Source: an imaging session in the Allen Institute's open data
# Cells that fill the gaps between pictures, and a V1 that fades when the mouse brakes

In the lateral visual area of this mouse, the largest signals of all during a missing picture came from a handful of big excitatory neurons. They belonged to a group, almost a third of the cells in their field, that becomes active on a blank screen and stops when an image arrives. Such behaviour is best known from inhibitory interneurons. Primary visual cortex held a different surprise. When the mouse braked to report a new picture, its neurons answered the next flash at only about a quarter of their usual strength.

## The circuit and the task

Primary visual cortex (V1) receives the main visual input from the thalamus. The lateromedial area (LM) lies beside it, takes much of its output and sends feedback. Excitatory neurons carrying the calcium indicator GCaMP6f were imaged in both areas about 11 times a second, in one six-month-old female mouse. There were 244 cells in V1 and 70 in LM at a depth of 275 µm, nominally layer 4, and 21 more in LM at 375 µm, nominally layer 5. "LM" below means the upper field. Response sizes are percentage increases in fluorescence unless they are compared with another response.

For an hour, one of eight photographs flashed for 0.25 s, with 0.5 s of grey between flashes. The picture repeated and then changed, and a lick within 0.75 s of a change earned water. Five minutes of grey came before and after the task, and a short film, shown ten times, ended the session.

The mouse knew these pictures from 54 earlier sessions, but one thing was new. For the first time, about 4% of flashes were left out, which stretched the grey to 1.25 s. The mouse ran for 87% of the task, at a median speed of 24 cm/s.

About half the cells were image cells, meaning that they answered at least one picture more strongly than the surrounding mesh of axons and dendrites, the neuropil. They made up 48% of V1 and 57% of LM. Four in five answered only one or two pictures.

## 1. Nearly a third of LM cells are active in the gaps

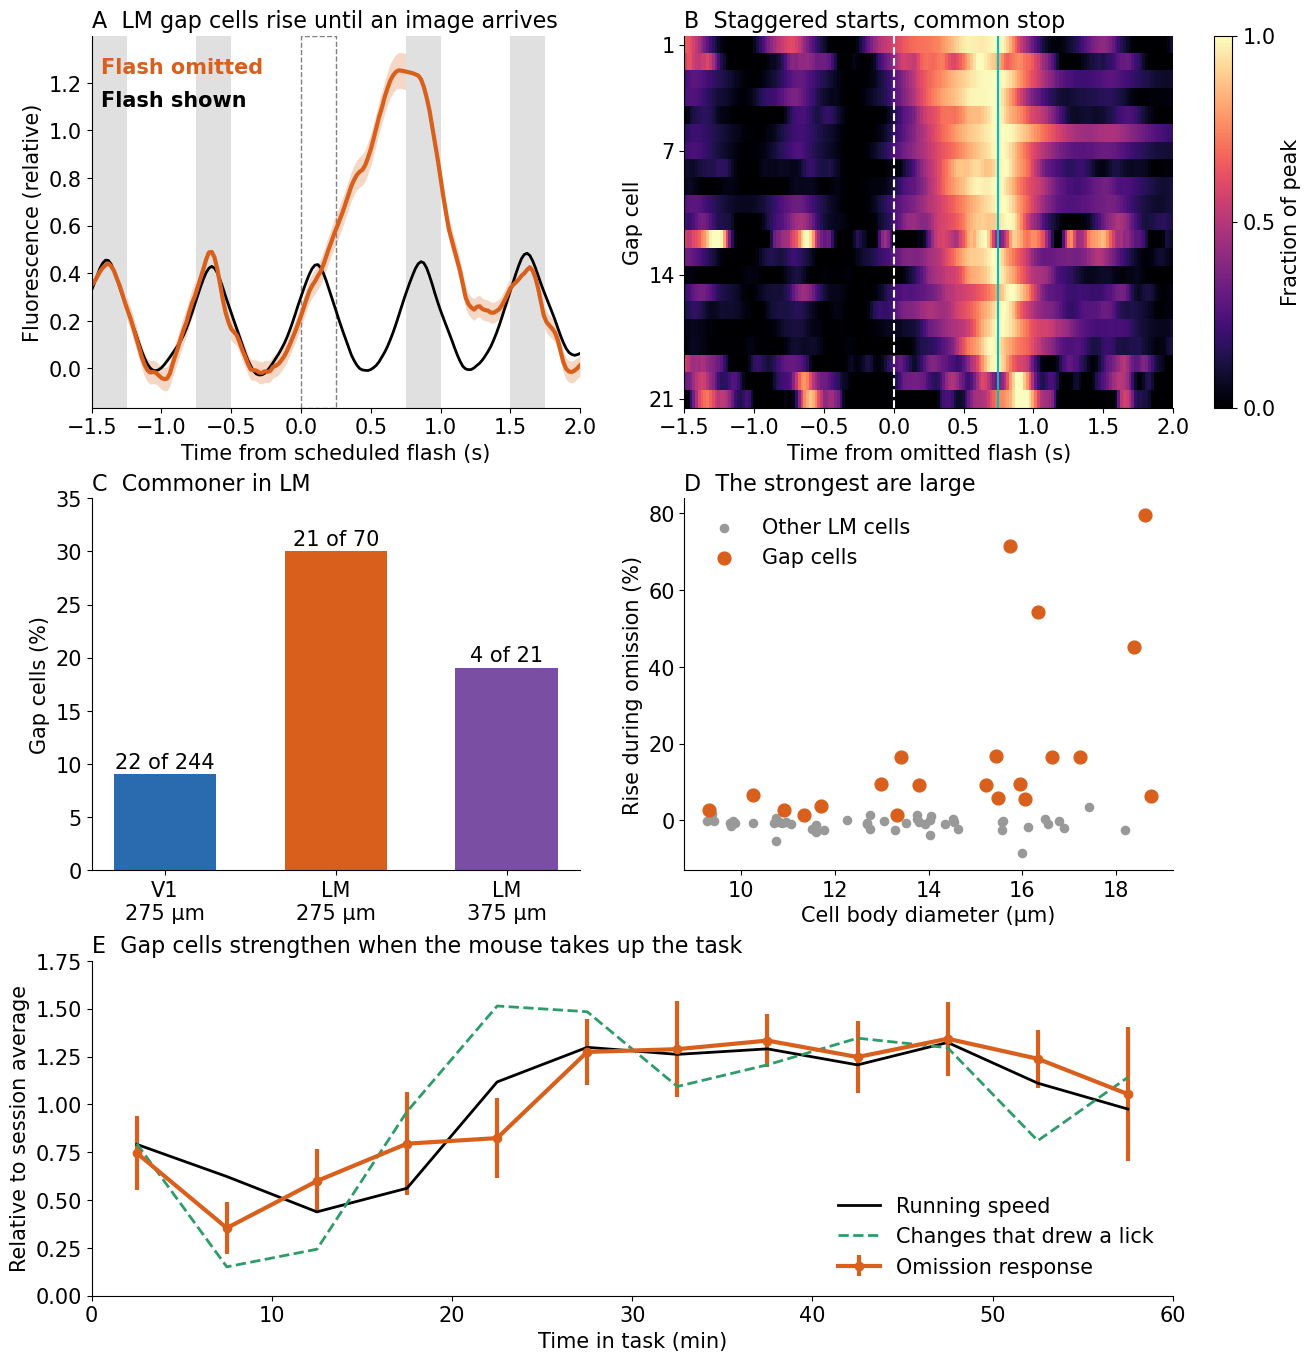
In LM, 21 of 70 cells (30%) grew more active during the 198 omissions. These will be called gap cells. V1 had 22 of 244 (9%), and deep LM had 4 of 21 (panel C). Only 5 of the 21 in LM were also image cells, so the two roles mostly fall to different neurons. Cells with both roles count as gap cells below.

Their strength was very uneven. The median LM gap cell rose by about 9%, against 3.7% in V1. Four LM cells rose by 45% to 80% and supplied nearly two-thirds of the group's signal. Gap cells in LM also had wider cell bodies than their neighbours, 15.4 against 12.8 µm, although bright cells may look larger. The four strongest measured 16 to 19 µm (panel D). V1 gap cells were of ordinary size.

The signal belongs to the cells themselves. It was about nine times the rise in the neuropil, and the brain shifted by only about 0.3 µm on average during omissions. All 17 LM cells picked out on half of the omissions responded again on the other half.

Other work on this task found such ramps common in VIP inhibitory cells and rare in excitatory cells of layer 2/3 (eLife 2020, PMC7043888). Electrode recordings found image-suppressed neurons more often in higher areas and deeper layers (Science Advances 2025, PMC12094227). One guess is that the large cells here are upper layer 5 pyramidal neurons, despite the nominal depth. If so, the contrast with V1 may be one of layer as much as area.

## 2. Gap cells are released by grey, with little sign of surprise

A cell that signalled a broken expectation should wait until the picture fails to appear. LM gap cells did not wait. Their inferred firing began to climb about 0.25 s after the previous picture ended, a quarter of a second before the next was due. Seventeen of the 21 climbed in ordinary gaps too, where the next flash cut them short (panel A above).

When the flash was missing, the climb simply went on, and firing more than doubled again. Cells reached half their peak at staggered times, the middle half of them between about 0.2 and 0.4 s after the missing flash. They stopped together (panel B): firing halved within about 0.1 s of the picture's return. The preceding picture mattered to only 5 of the 21, and not to the group as a whole.

Many also needed no rhythm. During the long grey after the task the group was twice as active as during the task, with 13 of the 21 cells rising, while most image cells grew quieter. In the grey before the task, once an opening burst had settled, their excess was about a quarter.

The likely mechanism is that each picture recruits inhibition that holds these cells down, and that a steady background drive takes over as the inhibition fades. Two observations show that this is incomplete. First, activity late in an omission was 2.8 times the level on prolonged grey. That overshoot could be a rebound from inhibition, or some contribution from expectation.

Second, the omission response doubled about 20 minutes into the task and then levelled off (panel E). While the mouse ran, it measured 0.60, 1.26 and 1.39 times its session average in successive thirds. The ramp in ordinary gaps grew less, by half at most. It is tempting to call this learning about omissions, but the mouse itself changed at the same time. After the first third its median speed rose from 13 to about 29 cm/s, and it licked at 57% of changes instead of 23%. A more active, engaged state probably strengthens the drive to gap cells, though one such transition cannot exclude learning or a shift of focus.

Movement does not create the response. It persisted at about half its average size when the mouse stood still, and at 87% when the mouse held its speed. It was unrelated to pupil size. Over the last 40 minutes it did not follow running speed from one omission to the next, so the lasting state seems to matter more than the pace of the moment.

## 3. The mouse overlooks the pictures that drive LM weakly

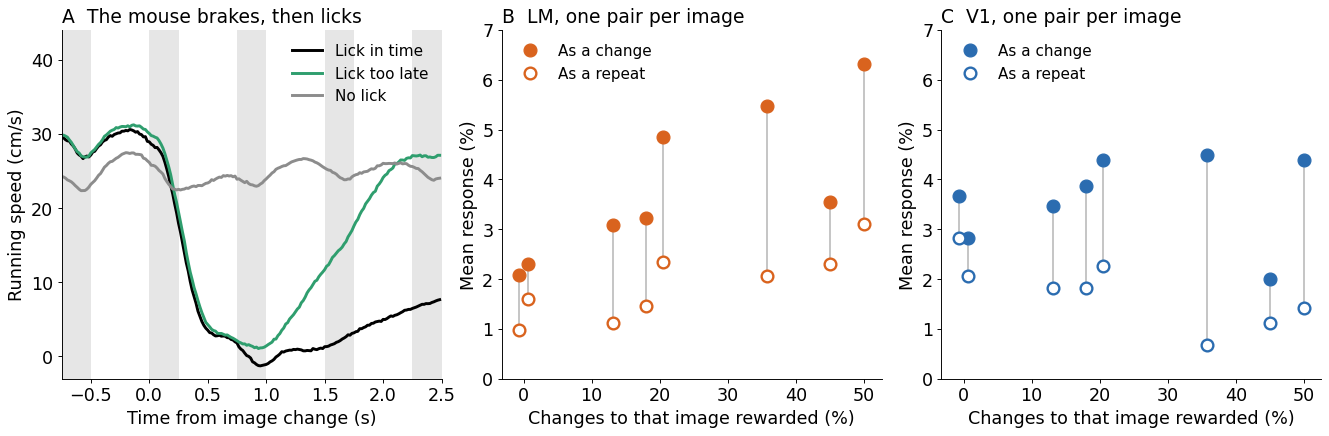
The mouse earned water on only 73 of 315 changes (23%), with 2 false alarms on 43 sham changes. It noticed more than that score suggests. On another 72 changes it licked just too late, at a median of 0.83 s. Its feet reported earlier than its tongue (panel A). From about 0.2 s after a change it braked, losing more than half its speed. When it had been running, it braked on virtually every change that drew a lick, timely or late, against 7% of repeats.

Success depended heavily on the incoming picture. The best picture was rewarded on 20 of 40 changes, and two pictures on none of 77. Going from one of the three worst pictures to one of the other five drew a lick, timely or late, 76% of the time. The same pairs in reverse drew a lick 6% of the time. The dissimilarity of two pictures therefore cannot be all that the mouse measures.

LM cells, leaving aside the gap cells, ranked the pictures almost as the mouse did (panel B). Their mean response to a change ran from 2.1% to 6.3%, and its rank correlation with success across the eight pictures was 0.92 (p = 0.003). The ranking was there within the first 150 ms, ahead of braking (0.91). It was also there on repeats, which the mouse seldom acted on (0.83). It weakened to 0.75 with all neuropil signal removed, and the few deep LM cells did not share it (0.04).

V1 was less orderly (panel C). Its correlation was 0.41, although a single picture spoiled it, and without that picture it was 0.90. On repeats V1 ranked the pictures roughly backwards (−0.74), and it was V1's extra response to a change that tended to follow success (0.71). The overlooked pictures were not invisible to V1. Its cells identified those three on 81% of changes, where chance is 12.5%.

A plausible mechanism is that the mouse acts when total activity in areas such as LM crosses a threshold, so that weak pictures fail however distinct they are. Silencing lateral visual areas is known to impair the detection of contrast changes (eLife 2021, PMC7990500). But this small LM sample showed little trace of the decision itself. For a given picture, its trial-to-trial variation barely predicted braking (correlation 0.15, against 0.14 in V1). In the first 150 ms it did not predict braking at all, whereas V1 did so weakly (0.2). Training could also have strengthened LM's response to pictures the mouse already favoured.

## 4. One missing flash makes an old picture look partly new

In both areas, the average response to a change was a little over twice the response to the same picture after many repeats. Much of that gain was diffuse. The neuropil gained about 2.5-fold, while the most reliable image cells gained about 1.4-fold in LM and little or nothing in V1. V1 image cells were mixed: 12 of 114 preferred the first flash, and about as many preferred late repeats. In LM, 12 of 35 preferred the first flash and few the repeats.

A single omission reproduced part of this. The picture that followed it, although unchanged, drove LM image cells to about 1.4 times their settled level, much as a change did. V1 image cells stayed near their settled level, once the fading calcium of earlier flashes is allowed for. The diffuse gain mostly failed to return, and the average response in both areas rose only 1.3-fold.

The mouse was partly fooled. It licked at 20% of these returning pictures, far above the 1% for ordinary repeats. Counting late licks too, it answered them about half as often as real changes, 22% against 46%. During the omission itself it slowed by about a fifth but licked only once in 155 opportunities, even though the gap cells were then at their most active. Its errors followed its usual preferences. It braked for 47% of returning pictures among the five it detected well, and for about 13% among the other three.

This fits a known model in which synapses weakened by repetition hold the memory of the last picture (PLoS Computational Biology 2021, PMC8480767). That model predicts both lopsided detection and false alarms after omissions. Here an extra 0.75 s of rest was sometimes enough to give the false impression of a change.

## 5. After the mouse brakes, V1 loses most of its response

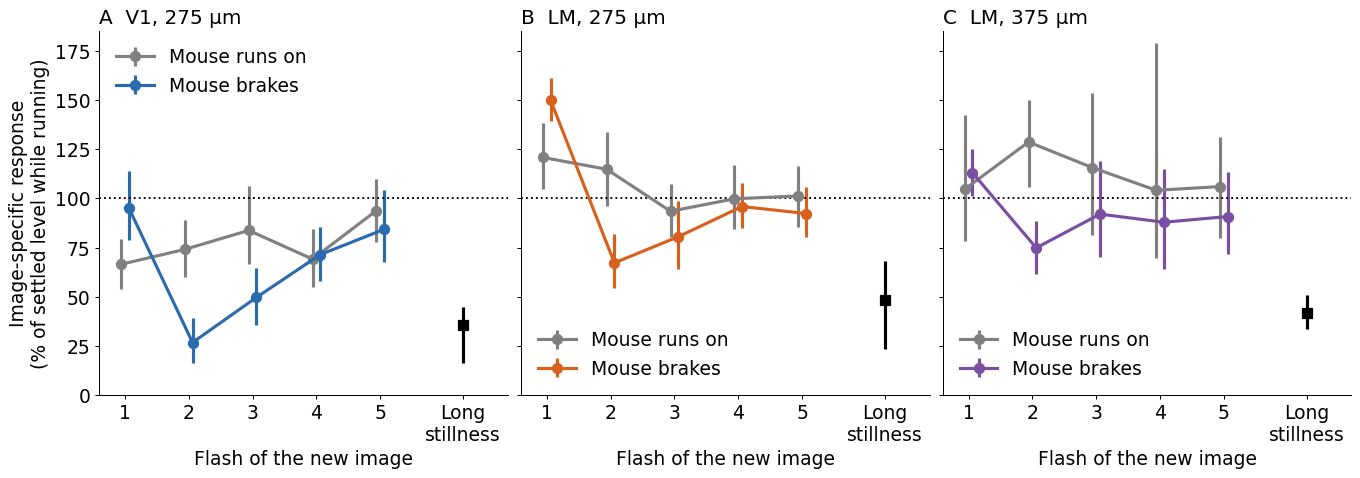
Adaptation alone should produce a smooth decline over repeats. Instead, the second flash of a new picture was the weakest, and later flashes recovered. The dip depended largely on what the mouse had just done.

The figure shows how much more image cells responded to their preferred picture than to ineffective ones, relative to late repeats during running and allowing for calcium left from the previous flash. When the mouse ran on through a change, V1 cells kept 74% of that response on the second flash. When it braked, they kept 27% (95% interval 16% to 39%; 167 trials). They recovered to 50%, 71% and 84% over the next three flashes, as the mouse picked up speed. LM cells kept 67% after braking, and the ten deep LM cells kept 75%. Braking mostly followed the well-detected pictures, but the V1 dip was at least as deep among those pictures alone.

Information fell with the response. Among the five well-detected pictures, V1 activity identified the right one on 87% of first flashes but only 40% of second flashes after braking. LM fell from 100% to 73%.

Running is known to raise the gain of V1 (eLife 2016, PMC5030095), and losing that boost could explain most of the dip. V1 cells kept 36% of their response during long stillness and 31% just after spontaneous full stops, close to the level after braking. LM also depended on running, and kept about half during long stillness. The dip did not need water, since V1 kept 32% after unrewarded braking. On the 28 brakes with no lick, V1 again kept about a third while LM was unaffected. The eye stayed open, gaze held steady, and pupil area changed by only about 2%.

Brain movement is the serious rival. Braking displaced the tissue by 3 to 4 µm, and V1 kept 30% on the calmer half of trials and 20% on the rest. A shift of focus may therefore exaggerate the dip. It is unlikely to be the whole cause, because the neuropil, which should tolerate small shifts, lost most of its response too, while LM cells moved as much and lost far less.

The probable cause is a loss of running-related gain, which takes hold in V1 within a second of braking. Part of what looks like adaptation in an average is thus a consequence of the animal's own action.

## 6. LM rises before this patch of V1

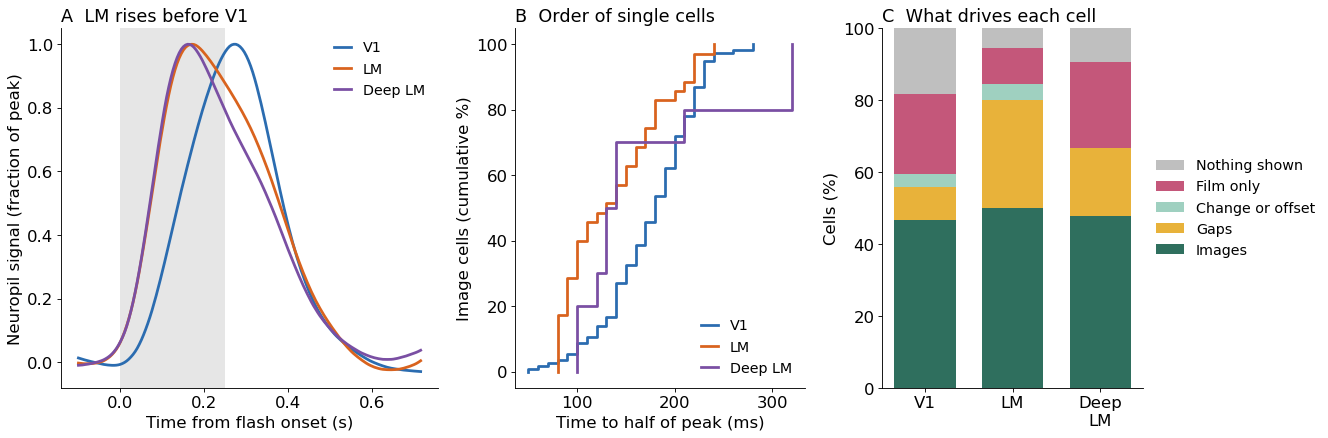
The anatomical hierarchy suggests that V1 should lead. Here LM image cells reached half their peak at a median of 130 ms after a flash began, and V1 cells at 180 ms (panel B). Most cells fell between 80 and 220 ms in LM and between 110 and 230 ms in V1. Each cell kept its place in that order across separate sets of flashes, with correlations of 0.88 and 0.80.

The neuropil agreed, reaching half height at about 80 ms in both LM fields and at 140 ms in V1 (panel A). That lead belongs mainly to repeated pictures, and it shrank to about 20 ms on changes. A clock offset between fields would shift the whole response, yet V1 and LM fell back through half height within about 10 ms of each other. V1 was slower to build.

These are rise times of calcium signals, and they do not show that LM spikes first. LM may be driven by faster V1 cells outside this field, or by the thalamus. The two fields may also view different parts of the pictures. Together with LM's smaller dip after braking, the timing suggests that these particular V1 cells are not the main source of LM's response.

## 7. Most cells that ignore the task answer the film

Of all 335 cells, 117 (35%) showed no clear response of their own to pictures, changes, picture offsets or gaps. Sixty-six of them responded reliably to the film (panel C above). That share, 56%, is no lower than the 52% among image cells. Silence in the task thus says little about whether a cell is visual. Eight still pictures probably just miss the features, such as motion, that many cells need.

That leaves 51 cells (15%) with no clear answer to anything shown, 45 of them in V1. Counting faint film responses would nearly halve that number. These cells were not inert. The median one produced 22 large calcium transients in the session, against 41 for image cells. They may be tuned to scenes that never appeared, or respond too weakly to stand out from the neuropil. That background is strong in V1, where 239 of 244 cells would pass as image-responsive under the usual, lighter correction for it. Cells that never fired are largely invisible to this method and are missing from the count.

## What the session adds up to

In this one mouse, LM holds two largely separate excitatory populations that take turns. One reports pictures, with a strength that matches what the animal detects. The other, led by a few large cells, builds up while pictures are absent, and did so more strongly once the mouse was running fast and working. The mouse licks at the return of a picture and almost never at its absence, so the strong gap signal is evidently not a command to lick. The V1 cells distinguish even the pictures that the mouse overlooks, but their voice depends heavily on whether it keeps running. Each area and depth was seen through a single small field, and whether these contrasts hold for the areas as a whole remains open.

